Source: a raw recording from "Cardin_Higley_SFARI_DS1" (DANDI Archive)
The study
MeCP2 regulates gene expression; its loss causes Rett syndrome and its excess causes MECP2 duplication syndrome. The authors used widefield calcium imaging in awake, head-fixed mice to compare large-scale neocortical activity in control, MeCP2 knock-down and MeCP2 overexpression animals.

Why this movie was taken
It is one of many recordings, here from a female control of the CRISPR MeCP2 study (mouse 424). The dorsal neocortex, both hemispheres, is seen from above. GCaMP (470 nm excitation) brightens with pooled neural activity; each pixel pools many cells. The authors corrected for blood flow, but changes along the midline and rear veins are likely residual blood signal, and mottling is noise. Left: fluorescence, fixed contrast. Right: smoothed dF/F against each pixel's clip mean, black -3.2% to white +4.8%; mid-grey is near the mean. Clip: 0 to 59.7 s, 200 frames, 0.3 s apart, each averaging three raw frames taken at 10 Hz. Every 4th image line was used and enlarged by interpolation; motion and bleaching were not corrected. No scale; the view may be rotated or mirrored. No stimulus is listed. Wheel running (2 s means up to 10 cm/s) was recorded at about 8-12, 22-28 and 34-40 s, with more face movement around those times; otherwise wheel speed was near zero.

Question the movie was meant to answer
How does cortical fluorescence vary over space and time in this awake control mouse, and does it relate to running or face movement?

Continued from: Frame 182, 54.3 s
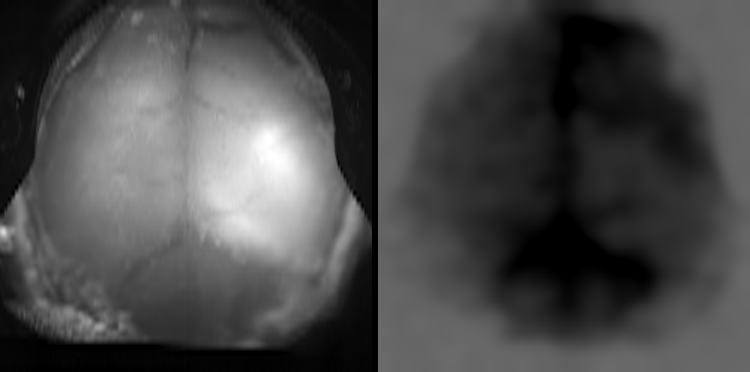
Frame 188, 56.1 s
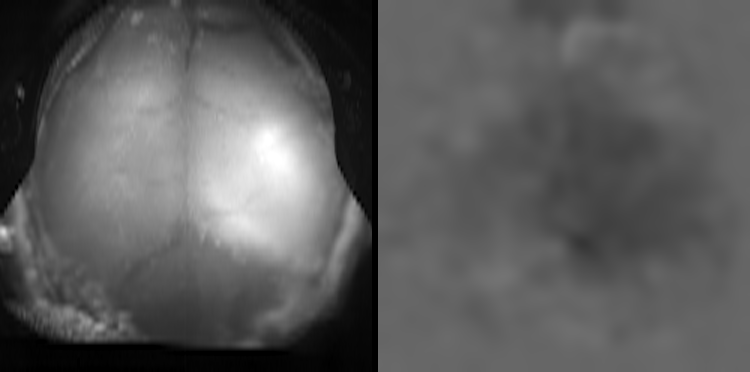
The cortex stays in its trough for about another half second, then recovers without running, though unevenly. At 54.6 s central cortex of the hemisphere with brighter raw fluorescence joins the drop, reaching about -2.3%, and posterior-medial cortex there reaches -2.7%. By 54.9 s the midline and the rear branch on the dimmer side have lightened, yet most cortex remains near -2 to -2.5%. Cortex outlasting part of the vessel signal makes a shared lull in synaptic and spiking activity more plausible there, although blood within the tissue could clear later than in large veins.

Both hemispheres then rise by about 0.7% within 0.3 s, and more slowly to 56.1 s. Frontal cortex returns near average first, while central and posterior cortex of the brighter hemisphere lags near -0.8 to -1%. It was also late to fall, which fits that region following its own slower course of activity or blood. The thin bright rim at the front follows a vessel-shaped line and is probably venous.

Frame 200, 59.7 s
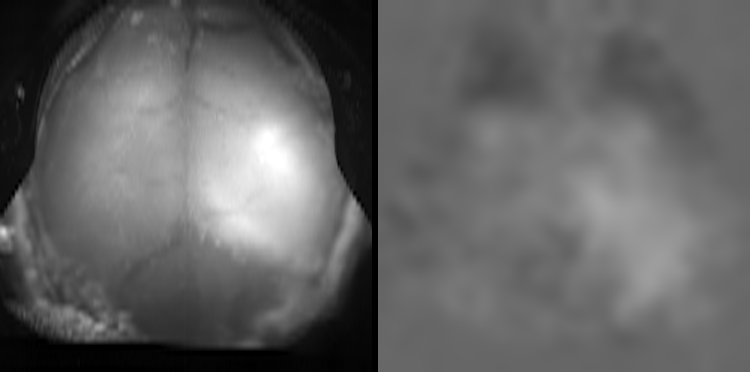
The cortex goes through one more trough while the mouse is not running, then ends the clip with central and posterior activity up and frontal activity still low. Most tissue is near average at 56.7 s, with the rear venous junction and one branch already darker. Cortex is about 1.1% below average by 57.0 s. The junction and one branch approach the display limit by 57.9 s, when the hemisphere with brighter raw fluorescence is near -1.6% and frontal cortex opposite is relatively spared. The trough becomes more even across hemispheres at 58.5 s, near -1.6%, and is still about -0.9% at 59.1 s. The vein-shaped darkening again fits blood absorption, perhaps with reduced firing.

Recovery then starts in one place: at 59.4 s central and posterior-medial cortex of both hemispheres jumps to about +0.5 to +1% while frontal and lateral cortex stays lower. By 59.7 s the rise has extended to posterior-lateral cortex, reaching nearly +2% in the brighter hemisphere, probably retrosplenial and visual. Paired frontal patches, probably motor cortex, stay near -0.8%. This front-rear split does not follow the midline or the rear junction, so regional synaptic and spiking activity is a likely cause.

Across the clip, broad activations occurred within all three running bouts, but large swings also occurred without running, so the link is suggestive only. Face movement rose mostly with running, and while the wheel was still its small changes did not go with higher cortical signal.

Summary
In this awake mouse, cortical neurons linked by local, thalamic and callosal connections share much of their activity; GCaMP reports their pooled calcium, mixed here with residual blood signal. Both hemispheres mostly rose and fell together within about a second, without a travelling front. Starting low at 0 s, the cortex recovered by 1.2 s, activated briefly at 3.0 to 3.6 s and dipped by 6.3 s.

Broad activations came early in the first running bout (9.6 to 10.8 s, the strongest), twice in the second (23.1 to 23.4 s and near 25.5 s) and at 35.7 to 37.2 s in the third. Troughs came between bouts (17.1, 21.3 and 31 s), then after running ended (42.0, deepest, then 44.1, 47.4, 54.3 and 57.9 to 58.5 s), and cortex stayed below average for almost all of 40 to 51 s. The midline and rear veins usually darkened most, often first, suggesting blood absorption, perhaps with reduced firing; at 17.1 s cortex darkened without the junction. Sideways brain movement was too small to matter. By 59.7 s, posterior and frontal cortex had separated.

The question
The movie answers the question partly. It clearly shows that fluorescence varies mostly as cortex-wide swings of a few percent, with some regional differences (15.6, 25.5, 36.6 and 59.7 s). Cortical signal was higher in running periods: its two-second means follow wheel speed (correlation 0.66) and face movement (0.59). Wheel speed is known only as two-second means, so lags between running and activation cannot be measured. The fades near 26.4 and 37.5 s came as the wheel slowed, but the volley at 23.4 s collapsed just before the fastest running. A smaller activation occurred with only a trace of wheel movement (3.6 s), and large troughs came long after running (47.4 and 54.3 s). Three bouts are too few to settle the relationship. Face movement overlapped with running, and with the wheel still it showed no positive relation to cortex here, though its range was small. In another clip of this mouse, 14 s of strong face movement without running left central cortex about 0.8% below its clip mean while the rear veins stayed bright.

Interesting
First, activations were brief volleys rather than sustained through running, with two in the second bout. They could follow changes in arousal or movement rather than wheel speed. In a second control mouse, running onset gave a peak above 4% followed by a lower but sustained rise, so short, slow bouts may show mainly the onset part. I am moderately sure of the timing, less of the cause. Aligning many bouts to wheel acceleration, pupil size and face movement, with acetylcholine or noradrenaline sensors, would test this.

Second, the sagittal and transverse sinuses brightened around running and stayed bright to 13.2 s after the first bout, then often darkened before the surrounding cortex in later troughs, as at 53.4 to 54.3 s. In other mice large draining and dural veins lose blood soon after locomotion starts [PMC11931294], which would brighten them, and refilling at rest would darken them. GFP without calcium sensitivity also changes by about 1% at locomotion onset [PMC12119086]. Reflectance imaging and GFP-only control mice would separate this from firing.

Third, paired frontal areas stayed low at 59.7 s while central and posterior cortex rose, mainly in the hemisphere with brighter raw fluorescence. Frontal and posterior networks may uncouple during rest; the asymmetry may reflect expression. My confidence is low, from one event. Longer recordings registered to an atlas, with simultaneous electrodes in both regions, would test it.

